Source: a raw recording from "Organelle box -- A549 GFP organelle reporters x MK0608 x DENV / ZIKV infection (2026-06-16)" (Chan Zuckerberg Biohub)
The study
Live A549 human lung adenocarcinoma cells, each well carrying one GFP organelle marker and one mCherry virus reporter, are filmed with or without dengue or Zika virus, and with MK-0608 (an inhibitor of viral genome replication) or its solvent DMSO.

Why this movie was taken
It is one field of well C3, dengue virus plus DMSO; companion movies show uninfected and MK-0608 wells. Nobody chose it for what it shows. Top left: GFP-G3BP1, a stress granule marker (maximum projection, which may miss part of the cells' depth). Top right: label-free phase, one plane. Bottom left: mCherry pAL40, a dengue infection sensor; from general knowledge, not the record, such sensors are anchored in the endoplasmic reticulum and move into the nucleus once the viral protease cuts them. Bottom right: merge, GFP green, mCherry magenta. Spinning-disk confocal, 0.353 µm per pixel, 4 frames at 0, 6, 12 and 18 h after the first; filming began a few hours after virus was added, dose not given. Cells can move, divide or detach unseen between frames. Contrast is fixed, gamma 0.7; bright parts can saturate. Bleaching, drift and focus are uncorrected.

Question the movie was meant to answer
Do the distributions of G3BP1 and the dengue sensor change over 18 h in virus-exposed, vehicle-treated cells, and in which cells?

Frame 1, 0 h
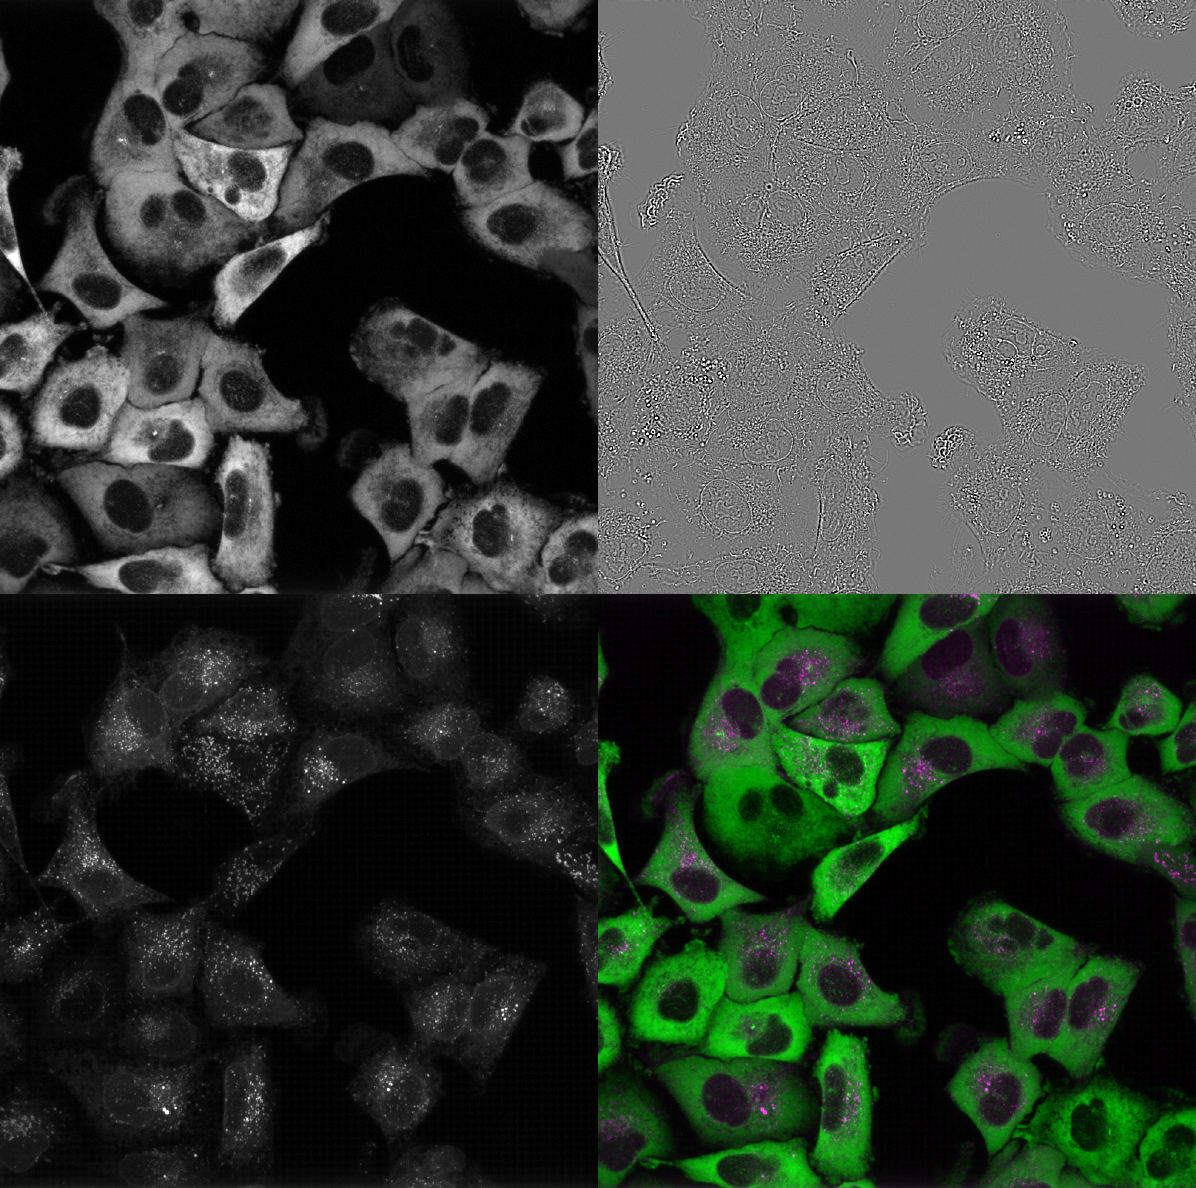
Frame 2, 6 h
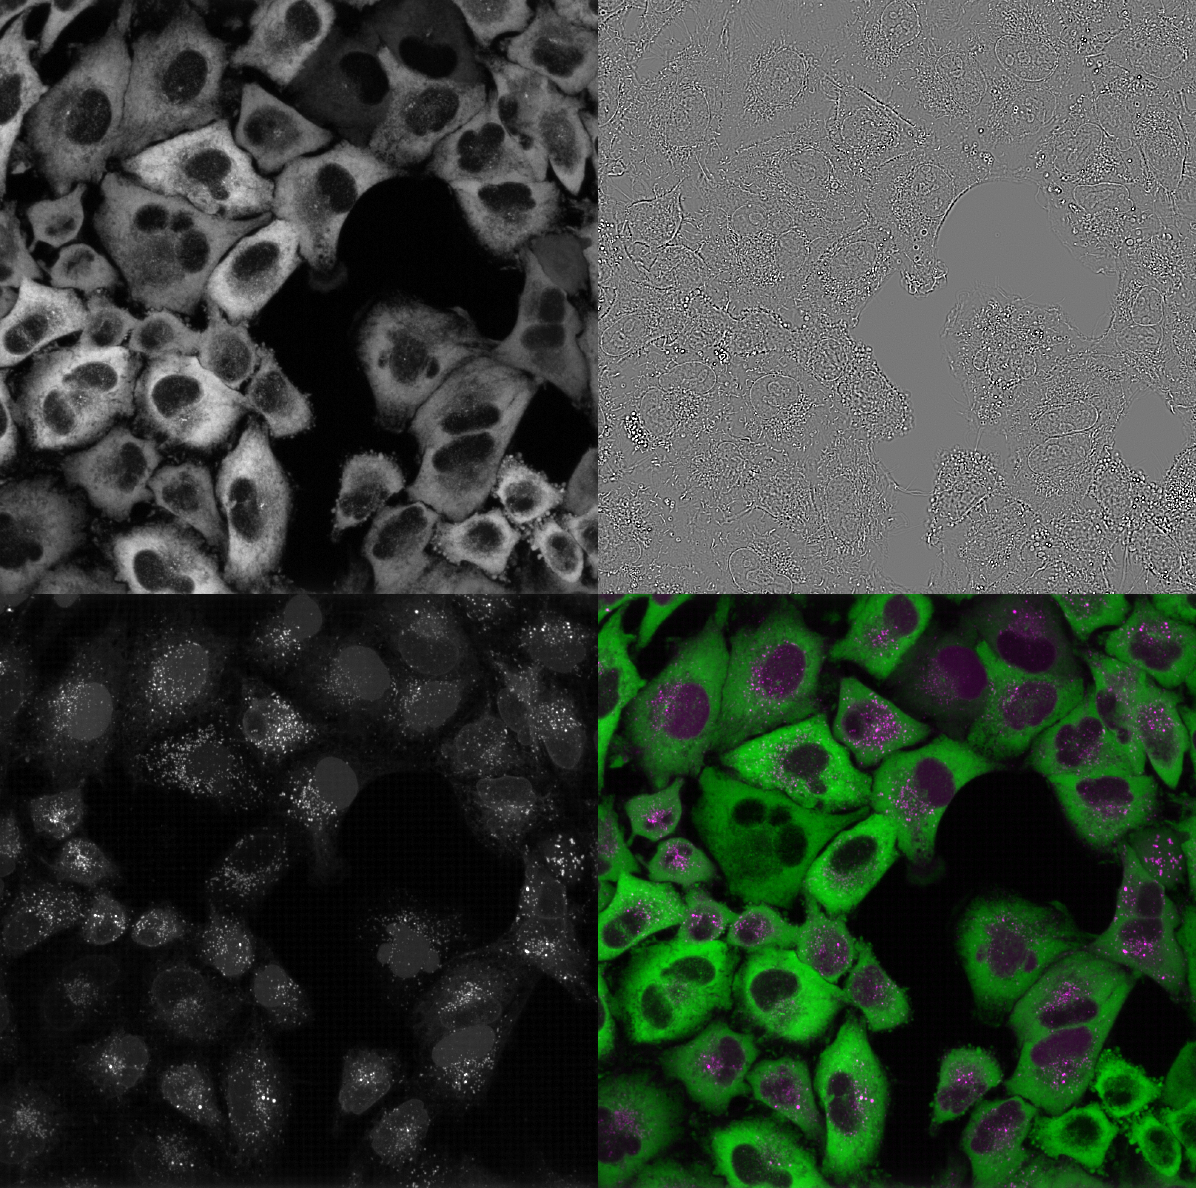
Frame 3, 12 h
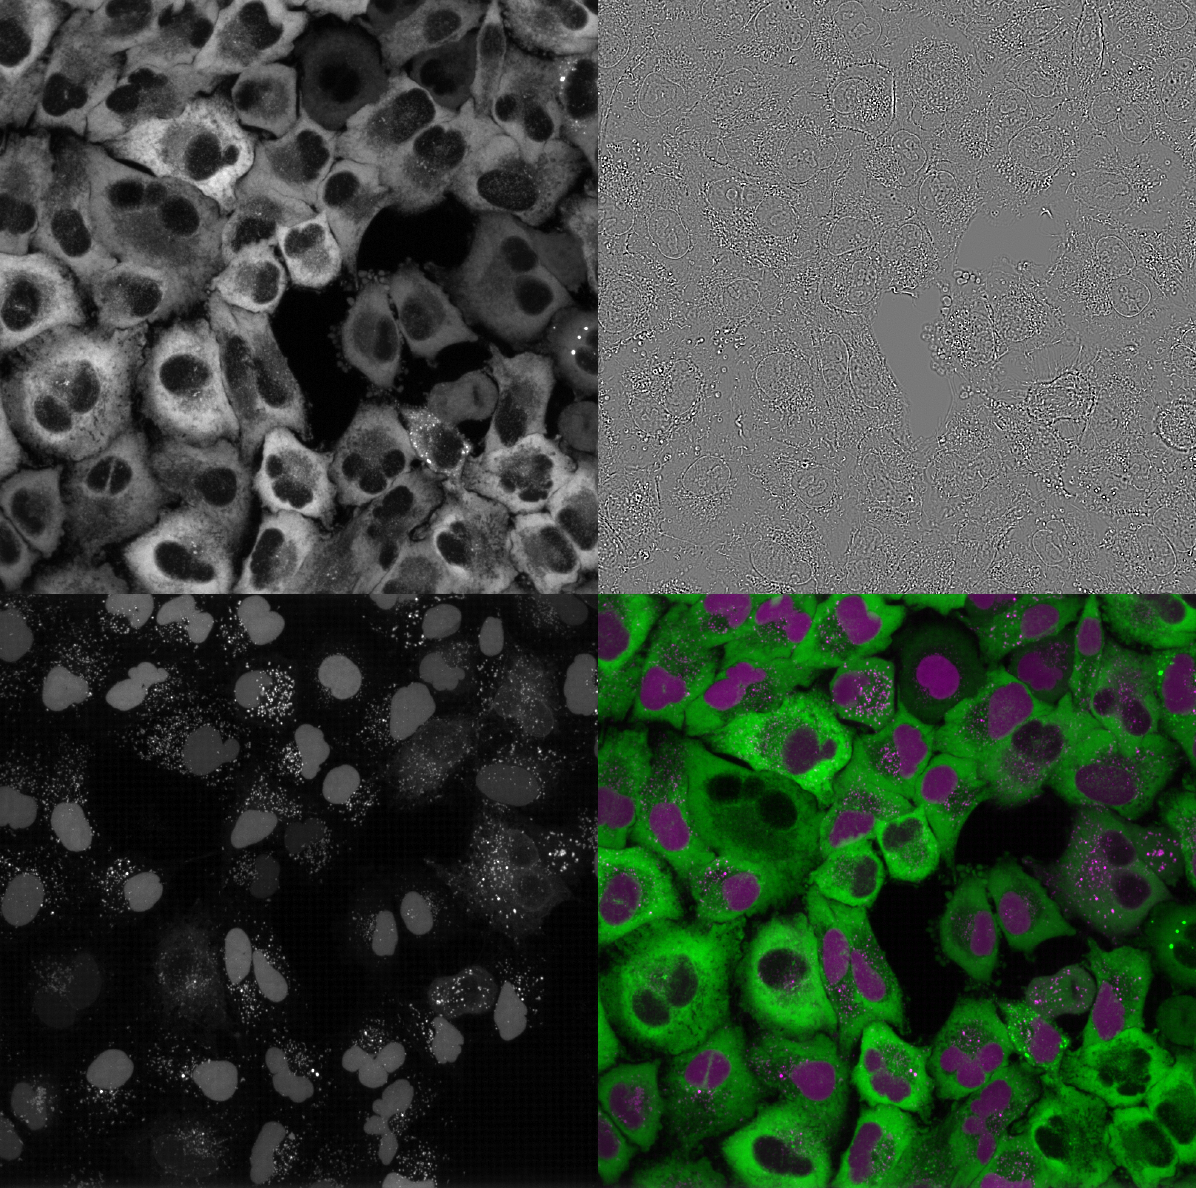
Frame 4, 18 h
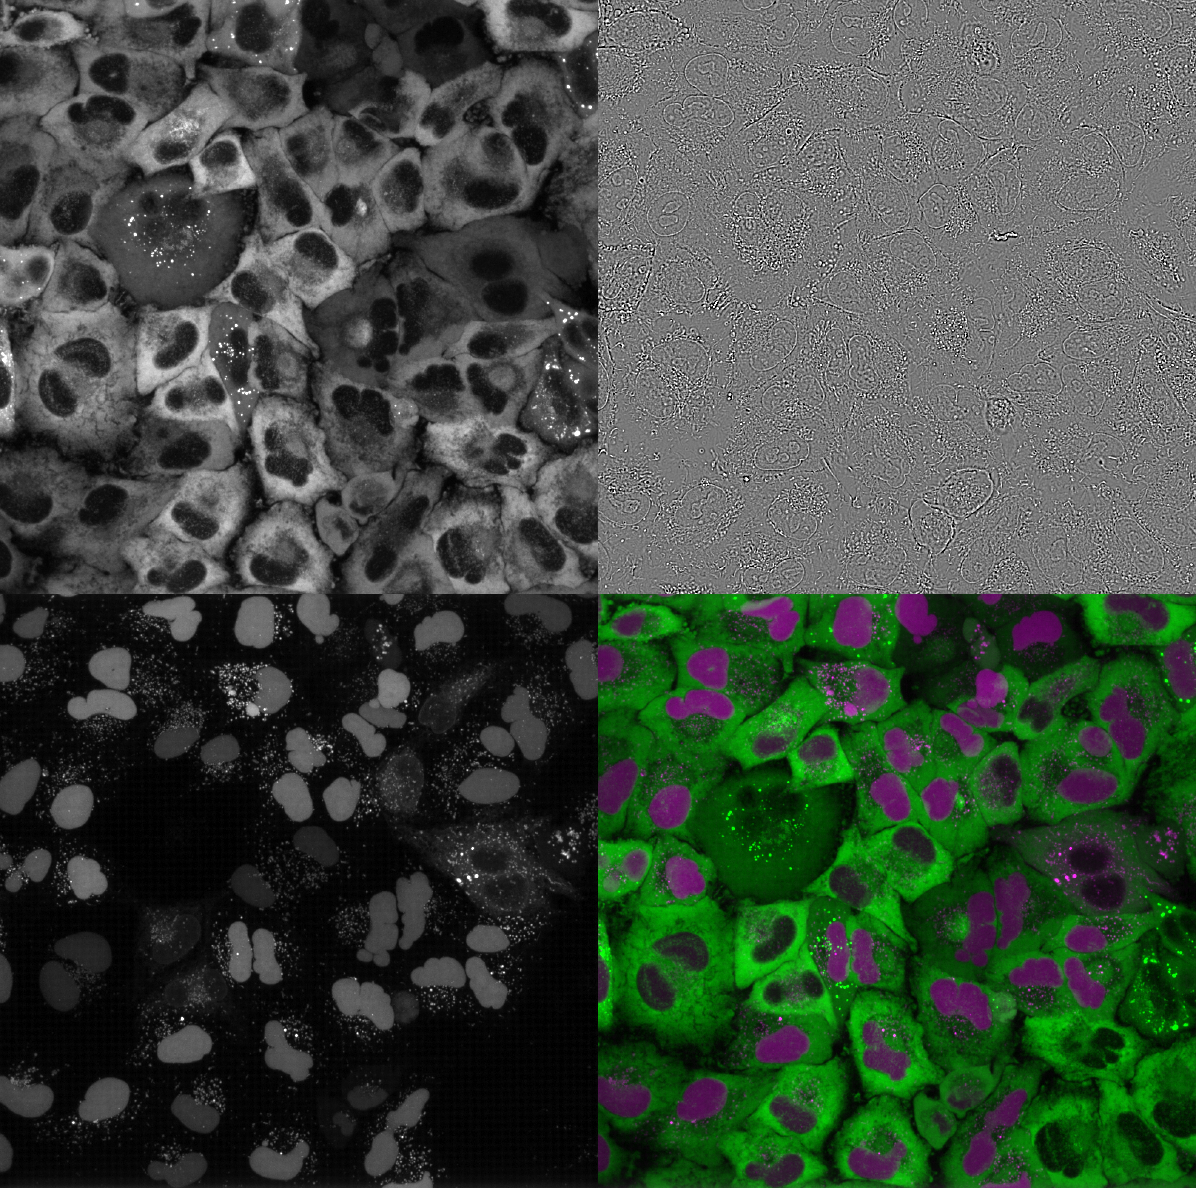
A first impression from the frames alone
Rounded juxtanuclear G3BP1 zones, at least one clearly brighter than the surrounding cytosol, form in cells with cleaved sensor. Seen: smooth, round, sharply bounded areas press into nuclei at 18 h. Some have a rim, and one is a compact bright ball. They are far larger than the stress-granule-like foci. The earlier notes record that they recur in another dengue field and are not evident in two uninfected fields. Established knowledge: dengue builds perinuclear ER-derived replication membranes, and G3BP1 has been reported to bind dengue non-coding RNA. Inference: the zone could be a viral compartment that excludes organelles while admitting or retaining G3BP1, and not just a dent in the nucleus. A thick centrosome/Golgi region in a maximum projection could look similar.

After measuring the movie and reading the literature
Round G3BP1 bodies beside nuclei in dengue-infected cells
In one dengue-infected well, about 14 of the lung-cell nuclei sampled at the last time point had a smooth ball or ring of the stress-granule protein G3BP1 beside them, and none were scored in samples from two uninfected wells or one infected, drug-treated well.

What could not be tested comes first: these movies hold no ER, Golgi, viral protein or viral RNA marker and no z-stack, and each condition is one well. Whether the bodies are viral compartments stays open.

The bodies themselves are real. At 18 h some cells in the dengue/vehicle well carry a smooth disc or ring of G3BP1, about 5-10 µm across, in the hollow of a bent or lobed nucleus. My first intensity profiles were off-centre and are replaced by a check: the core outshone its immediate surround in 19 of 21 hand-picked zones, but clearly exceeded peripheral cytosol in only 11 of 21.

Two partly blind scorings agreed. Counting each zone once, 9 of 86 and 8 of 41 nuclei in the dengue/vehicle well had one at 18 h (about 14 distinct zones over three fields). None was scored in 61 and 54 uninfected nuclei, in 30 and 28 nuclei of the MK-0608-treated infected field, or in the dengue well at 6 h (0/23) or 12 h (0/43). The contrast with uninfected cells is firm within these fields; that with the drug field is weaker (p=0.11 and 0.018).

Two automatic measures did not back the visual score. One fired everywhere. The other, G3BP1 at the centre of the sensor puncta, was slightly higher in C3 than in uninfected cells (p=0.007) but equal to the drug field (p=0.52). Neither was shown to detect the visible bodies, so they do not refute them, but they limit the claim.

At 12 h many nuclei already held cleaved sensor, and the drug field's 29 scored sensor-positive nuclei (12 and 17; the rounds overlap) had no zones. This suggests the bodies need more than cleavage: genome replication, or simply more time. Delayed infection under the drug would look the same.

The best-supported explanation is a late virus-organised compartment that admits, and sometimes concentrates, G3BP1. Dengue and Zika main replication compartments match in place, size and lateness (PMC10754076), and G3BP1 meets Zika dsRNA and replication fractions (PMC6613768). The main rival is a reshaped centrosome/Golgi/vimentin region without viral RNA; rare G3BP1 specks at 18 h fit both. Maximum projection could produce weak discs from thick cytoplasm. It explains poorly the dark-centred rings, the brightest balls and their absence from equally dense controls.

The record reports none of this. G3BP1 at flavivirus replication sites is known; what remains new is the rounded body in living dengue-infected A549 cells and its late onset. Decisive tests: z-stacks, staining for dsRNA/NS3/Golgi/vimentin with G3BP1, matched SEC61B wells, more wells, later drug-arm times, and a scorer who has not seen the fields.

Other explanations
1. Virus-reorganised centrosome/Golgi/vimentin cage or aggresome-like area without viral RNA (27%). For: centrosomal position; sensor puncta surround or overlie it; control-type specks are rare in C3 at 18 h. Against: nothing direct; not separable without markers.
2. Projection or thickness effect of a bulging juxtanuclear region (10%). For: maximum projection; about half the zones are no brighter than peripheral cytosol; automatic test negative vs D3. Against: dark-centred rings and sharply bounded balls up to several-fold brighter; not scored in equally dense controls with lobed nuclei.
3. Ordinary stress granules or debris (2%): granule cells show many small saturated foci instead.
4. Crowding or time in culture alone (1%): control fields at 18 h are as dense (79-84 segmented objects vs 74-84).
5. mCherry bleed-through: no matching mCherry body; rejected.
6. Scorer expectation: partly blind; cannot be excluded as inflating the contrast.

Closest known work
Nearest: PMC6613768 (passages read): G3BP1 colocalises with dsRNA and partly with NS5 in Zika-infected Huh7 and co-purifies with replication complexes. Same: flavivirus, G3BP1 at replication sites. Left as new: dengue, living A549, a rounded or ring-shaped body, its late timing.
PMC10754076 (passages read): Zika and dengue gather ER into perinuclear main replication compartments of 50-300 µm2, rising from 16 hpi. Same place, size, lateness. Differs: ER marker; searches in it for 'G3BP' and 'stress granule' gave no passage.
PMC4081823 (passages read): endogenous G3BP1 colocalises with DENV-2 3'UTR RNA in cytoplasmic puncta in HuH-7. Differs: puncta.
PMC10830107 (passages read): WNV/Zika RNAs prone to G3BP1-dependent condensation; G3BP1 excluded from the SARS-CoV-2 replication organelle. Differs: granules.
Abstracts only: PMC12282152 (arterivirus recruits G3BP1), PMC12968617 (vimentin cage in DENV/ZIKV), PMC13517270 (Zika compartment beside the nucleus).

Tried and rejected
Automated blob contrast: no discrimination; unusable detector. Sensor-puncta-centred G3BP1 ratio: small C3 vs uninfected shift, none vs D3. A check radial profiles: off-centre by ~8 px, replaced by a check. Saturation and mCherry bleed-through as causes: rejected. Same-cell tracking across 6 h: not attempted, cells move too far. Phase panel: granular texture, no clean boundary, uninformative.

